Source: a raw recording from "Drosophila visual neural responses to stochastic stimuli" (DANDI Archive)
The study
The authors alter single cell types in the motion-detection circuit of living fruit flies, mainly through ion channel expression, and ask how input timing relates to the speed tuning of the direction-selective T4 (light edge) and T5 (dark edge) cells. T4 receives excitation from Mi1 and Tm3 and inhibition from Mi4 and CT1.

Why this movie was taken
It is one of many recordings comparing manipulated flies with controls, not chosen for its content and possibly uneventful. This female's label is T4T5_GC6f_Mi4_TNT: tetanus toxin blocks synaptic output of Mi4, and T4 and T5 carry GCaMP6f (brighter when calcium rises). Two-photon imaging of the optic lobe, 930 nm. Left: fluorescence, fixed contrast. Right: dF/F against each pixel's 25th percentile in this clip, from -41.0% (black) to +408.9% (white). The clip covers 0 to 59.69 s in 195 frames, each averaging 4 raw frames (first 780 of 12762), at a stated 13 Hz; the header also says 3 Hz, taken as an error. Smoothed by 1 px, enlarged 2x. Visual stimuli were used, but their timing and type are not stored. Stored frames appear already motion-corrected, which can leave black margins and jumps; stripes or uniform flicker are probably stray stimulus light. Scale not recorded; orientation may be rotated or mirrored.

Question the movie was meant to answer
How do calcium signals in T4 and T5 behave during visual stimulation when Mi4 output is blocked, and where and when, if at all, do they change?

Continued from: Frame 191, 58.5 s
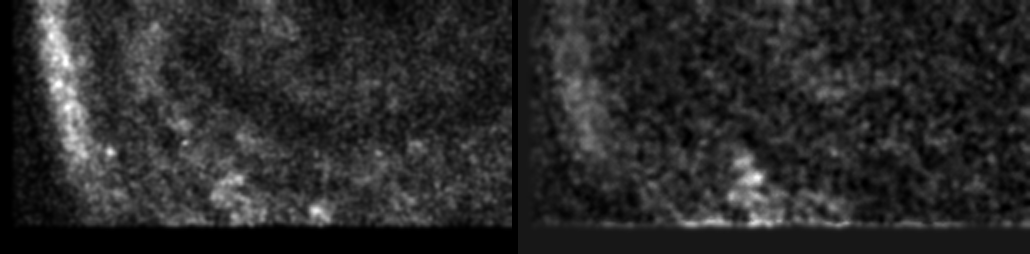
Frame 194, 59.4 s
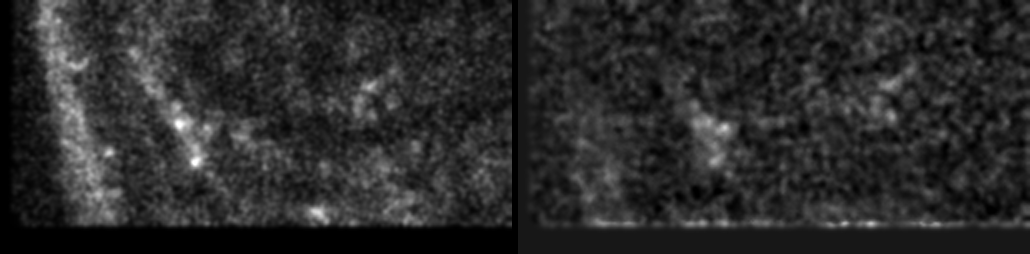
The T4/T5 middle strip now carries a second wave, closely repeating the order of the first episode. The lower cluster fades from 58.8 s as elongated neurites higher up switch on. Their excess moves down the strip by 59.1 s and resolves by 59.4 s into a row of varicosities, matching the state at 10.2 to 10.5 s about 49 s earlier. The steep band's weak excess again moves toward its lower end, and branched neurites on the inner side of the curved band begin to rise.

A compact group at the curved band's lower end also peaks at 58.8 s and drops by 59.1 s; the same group brightened around 9.8 s, at the matching point of the first episode. The margin is not brightest at 58.8 s, so calcium entry is likelier than movement.

This match, unlike the second episode, suggests that the same stimulus returned after a different one. The scene brightened in all three, so another direction or speed is likelier than another polarity. With Mi4 silenced, recruitment therefore remains ordered and repeatable. Whether its timing or speed tuning is altered needs controls and stimulus times, and the clip ends before this response decays.

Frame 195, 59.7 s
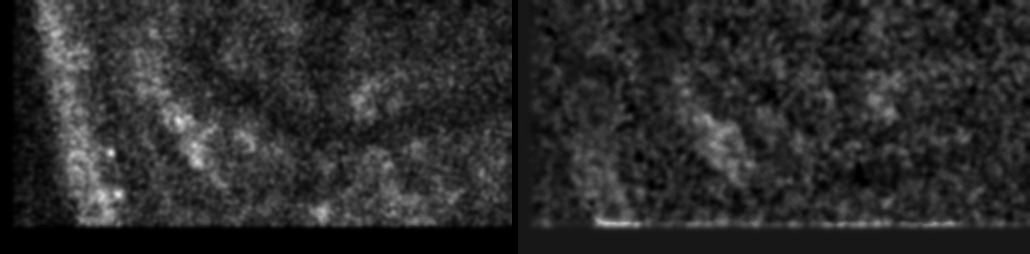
The second wave in the T4/T5 middle strip is spreading and starting to weaken as the clip ends. The brightest varicosities of 59.4 s lose their peaks by 59.7 s, while a more even, moderate excess occupies the strip and reaches slightly farther down. Excitation is probably leaving the first terminals, where calcium clearance takes over, as their neighbours are recruited. A slight focus change could also blunt the peaks, since the lower compact spot beside the steep band reappears.

The episodes align best about 49.2 s apart, so the matching stage of the first is near 10.5 s. There, too, the inner branches were weakly active and the steep band's lowest end was rising. The repeat is therefore faithful in order and place, but roughly half as strong in most strips, which adaptation or a slightly different focal plane could explain.

With Mi4 silenced, these neurons still give brief, local, sequential responses separated by rest, each while the scene brightens. They are thus probably T4. Whether Mi4 loss alters their timing or speed tuning needs controls and stimulus records.

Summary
T4 and T5 compare light signals from neighbouring points in visual space and report the direction of edges through calcium-dependent output. In this fly, tetanus toxin blocks Mi4 output, removing one source of T4 inhibition but leaving CT1 inhibition and Mi1 and Tm3 excitation.

The cells rested until about 8 s. Calcium then rose in a patch on the inner side of the curved band and travelled down the steep band and the strip between the bands. A second wave followed in that strip (9.8 to 11.1 s). Branches farther along the inner side and a group across the curved band responded last, and all were near rest by 13.2 s. A second episode, from 33.5 to 38 s, recruited these sites in a different order and ran up the middle strip. A third began at 57.8 s and closely resembled the first, at roughly half its strength in most strips, but the clip ended during it. Between episodes the cells rested, apart from a small, brief event at 42 s. Stray display light, visible even beyond the tissue, rose during each episode, then stayed high and fell again without a response. Moving light edges therefore probably drove the episodes.

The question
The movie answers this partly. With Mi4 output blocked, T4/T5 calcium signals are strong, local and brief, and pass between neighbouring neurites in three episodes (8.0 to 13.2, 33.5 to 38 and from 57.8 s). The frames at 8.3 to 12.6, 33.8 to 37.2 and 57.8 to 59.7 s show where and when. Frames such as 21.2 s show rest in steady light, without visible afterdischarge.

The link to vision is well supported: a control fly and other flies of the study show nearly the same course of stray light. The active cells are probably T4, because they respond to brightening only and T4 prefers light edges (PMC7069908). An effect of Mi4 loss on timing, direction or speed tuning cannot be read without stimulus records and matched controls. A steadily altered baseline would also escape dF/F, which the stray light lifts slightly.

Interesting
First, no arbor responds when the scene darkens (21 to 25.5 s and 45 to 50 s). In the control fly one smooth band answers brightening and another darkening, like T4 dendrites in the medulla and T5 dendrites in the lobula. By analogy the steep band here may be medulla layer 10, and T5 may be missed by this plane or direction. Another Mi4-silenced fly does respond to darkening, so the toxin alone is an unlikely cause. Confidence is moderate; T4-only and T5-only GCaMP6f would test it.

Second, the second episode reverses the order along the middle strip and peaks last at the steep band's upper end, whereas the third repeats the first. The light edge probably changed direction, and perhaps speed. I am confident of the orders, less of the cause. Stimulus logs would settle it, and also explain why two waves pass down the same strip in the first and third episodes.

Third, thin neurites form a V between strips from 36.9 to 37.5 s. If the steep band holds T4 dendrites, they may be T4 axons on their way to lobula plate terminals, but overlapping neurites could look alike, so confidence is low. Sparse labelling with fast volumetric imaging could trace them.

